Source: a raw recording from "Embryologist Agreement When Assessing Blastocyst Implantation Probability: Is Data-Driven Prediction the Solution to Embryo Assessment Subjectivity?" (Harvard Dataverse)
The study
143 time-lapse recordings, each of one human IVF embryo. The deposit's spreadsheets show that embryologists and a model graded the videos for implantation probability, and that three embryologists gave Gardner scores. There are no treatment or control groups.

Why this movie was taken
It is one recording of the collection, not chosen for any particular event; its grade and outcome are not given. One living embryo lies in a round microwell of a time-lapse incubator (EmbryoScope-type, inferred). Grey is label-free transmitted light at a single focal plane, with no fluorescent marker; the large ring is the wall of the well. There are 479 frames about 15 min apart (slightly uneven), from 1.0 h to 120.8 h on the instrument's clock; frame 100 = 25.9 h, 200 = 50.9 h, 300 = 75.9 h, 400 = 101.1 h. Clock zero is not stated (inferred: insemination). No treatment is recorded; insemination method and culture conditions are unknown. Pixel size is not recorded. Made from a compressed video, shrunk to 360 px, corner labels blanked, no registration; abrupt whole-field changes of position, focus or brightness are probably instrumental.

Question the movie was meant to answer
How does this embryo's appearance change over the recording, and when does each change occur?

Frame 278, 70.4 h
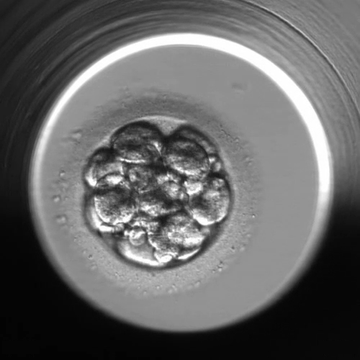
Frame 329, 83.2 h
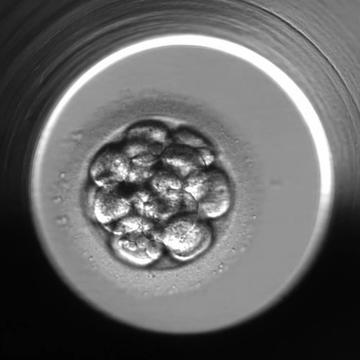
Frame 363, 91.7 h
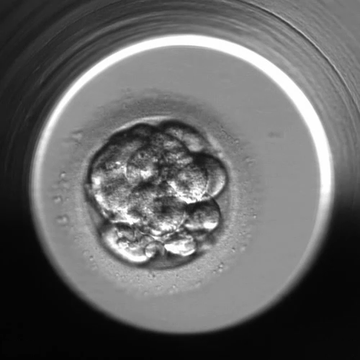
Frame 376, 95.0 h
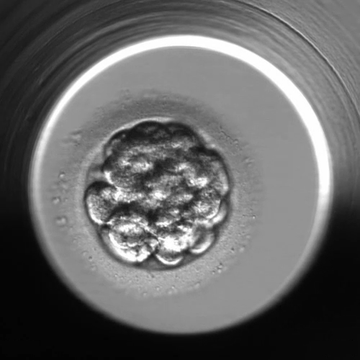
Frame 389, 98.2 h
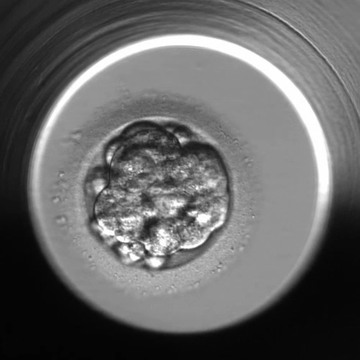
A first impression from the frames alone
One body-filled cell stays out of cleavage for about a day and may be the source of the excluded material. Seen: the pale lower-left cell keeps small rounded bodies over or inside it from about 70 h to 94 h, with no clear division while others cleave. From 95.5 h a cluster of small bodies sits at the same place and is left outside the morula. Inference: a vacuolated or multinucleated, cell-cycle-arrested blastomere may have broken up or been shed during the fifth cleavage wave. This goes beyond simple exclusion, since the arrest would come many hours before compaction. The link is weakened by a short gap near 95 h when the bodies could not be distinguished.

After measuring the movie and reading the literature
A late, fragment-covered cell beside the morula
In one human IVF embryo, one pale cell with small round fragments against it was still undivided a few hours after its neighbours had changed, and around 98 hours pale pieces appeared in its place outside the compacting embryo, but the cell could not be followed through that moment and arrest is not shown.

First, what failed: the pale cell cannot be tracked to the excluded pieces. Between frames 388 and 389 (~98 h) the pattern in its sector correlates at only 0.08, while the rest of the embryo also churns; a control rotation was recovered exactly. Nuclei, DNA, cell death and other focal planes cannot be examined.

What is seen, in one cell of one embryo: a pale lower-left blastomere appears at about 70 h, apparently separating from its right-hand neighbour. Its sector stays unbroken until about 97.7 h, without a division-like change before frames 383-391. By 390-391 two pale pieces lie there outside the morula, one with bodies; a third appears by about 398-402. They later flatten and are not recognisable at the end.

Two parts of the first reading need narrowing. Most of the 'day' is a shared interphase: the whole embryo is quiet from about 73 to 91 h. Of five neighbouring regions, two change at about 86 h and three at 91-95 h, so the cell is at most about six hours behind the late ones. Also, the one body that could be tested lies against the cell rather than in it: it overhangs the perivitelline gap at frames 340-364, then jumps about one radius in one frame while the outer cell edge stays put. A bleb is possible and the smaller bodies are untested. Granules beside the cell just earlier, and a fragment burst at the second cleavage, suggest fragments.

The confusing gap near 95 h is only about three frames; the true break is at 98 h. Thinning of the pale crescent at 383-388, followed by small bright pieces, fits break-up at least as well as division. No averaging or projection was used, but one focal plane could itself make a cell seem to split or vanish.

One of three other movies, DWCV_908, has a large excluded cell with bodies beside it, present from frame 374 to 394 and later; missed division was not tested. The other two show no comparable case in the frames sampled.

The record is silent and the source paper was unavailable. The nearest paper opened, PMC5575028, followed abnormally dividing cells to exclusion with genotyping. Exclusion occurred in 29.5% of 281 morulae in PMC9883889; expelled cells are often aneuploid (PMC10310642).

I favour ordinary exclusion of a late, fragment-associated blastomere (about 50%) over arrest with break-up (25%) or pieces from other cells (20%). Z-stacks with a nuclear label at 92-99 h would decide.

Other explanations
(a) Cell-cycle-arrested, abnormal cell that broke up and was shed at ~98 h (first reader): about 25%. For: longest interval of the 6 ROIs; the crescent thins at 383-388 and small bright pieces appear at 387-389 before larger ones, which fits break-up at least as well as division. Against: its lag behind 3 of 5 neighbours is only hours; the bodies were present ~27 h before, so they are not products of that break-up. (b) The later pieces came from other cells and the pale cell was incorporated or moved out of plane: about 20%. For: tracking fails at 388-389, the embryo churns, a granular neighbour slides over at 374-377, a third piece appears. Against: same sector, and a body-bearing piece present by 389-390. (c) Vacuolated or multinucleated cell: about 5%. Against: the 1 body that could be tested overhangs the cell edge and jumps about one radius in 15 min; the smaller bodies are not excluded, and a surface bleb is possible. (d) Instrument artefact: under 1%; a focal-plane effect on the split itself is included in (b).

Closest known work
Nearest, opened (passages): PMC5575028. In some embryos abnormal later cleavages were identified by time-lapse and the cells followed; they failed to be incorporated at compaction and stayed outside the blastocyst; excluded cells often lost chromosomes. Same: following an abnormal cell to exclusion, the core of the claim. Differs: there the defect is an abnormal mitosis, with DNA evidence; here only lateness, without DNA and with a tracking break. PMC9883889 (opened, passages): of 281 morulae, 29.5% partial compaction with exclusion, 12.5% extrusion, 12.5% both; no tracing of one cell's interphase in the passages read. PMC8836137 (opened, passages; review): fragments as membrane-bound extracellular cytoplasm in the perivitelline space; cites Lagalla et al. on excluded cells and aneuploidy. PMC10310642 (opened, passages): 18 of 21 sets of expelled arrested cells or debris chromosomally abnormal. Not opened, abstracts only: PMC10772106, PMC13124717, PMC9627164, PMC7571684. Left as new: at most the detail that fragments lay on one late cell for about a day before pieces appeared there, in one embryo.

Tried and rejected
Automatic ring fits: too unstable in crowded frames for a continuous track; only margin position, overhang and the 365-366 jump are used. Outer polar band r = 64-68 lay mostly outside the cell; only r = 52 is used. Rotation of the whole embryo as the cause of the 387-391 change: best whole-embryo shifts were 0-3 deg per frame, so a rigid rotation does not explain it, but low correlations leave non-rigid or out-of-plane movement open. A one-to-two division claim from my first draft is withdrawn for that reason. Fixed-ROI traces do not follow lineages. Cell counts after ~91 h and excluded volume were not attempted.

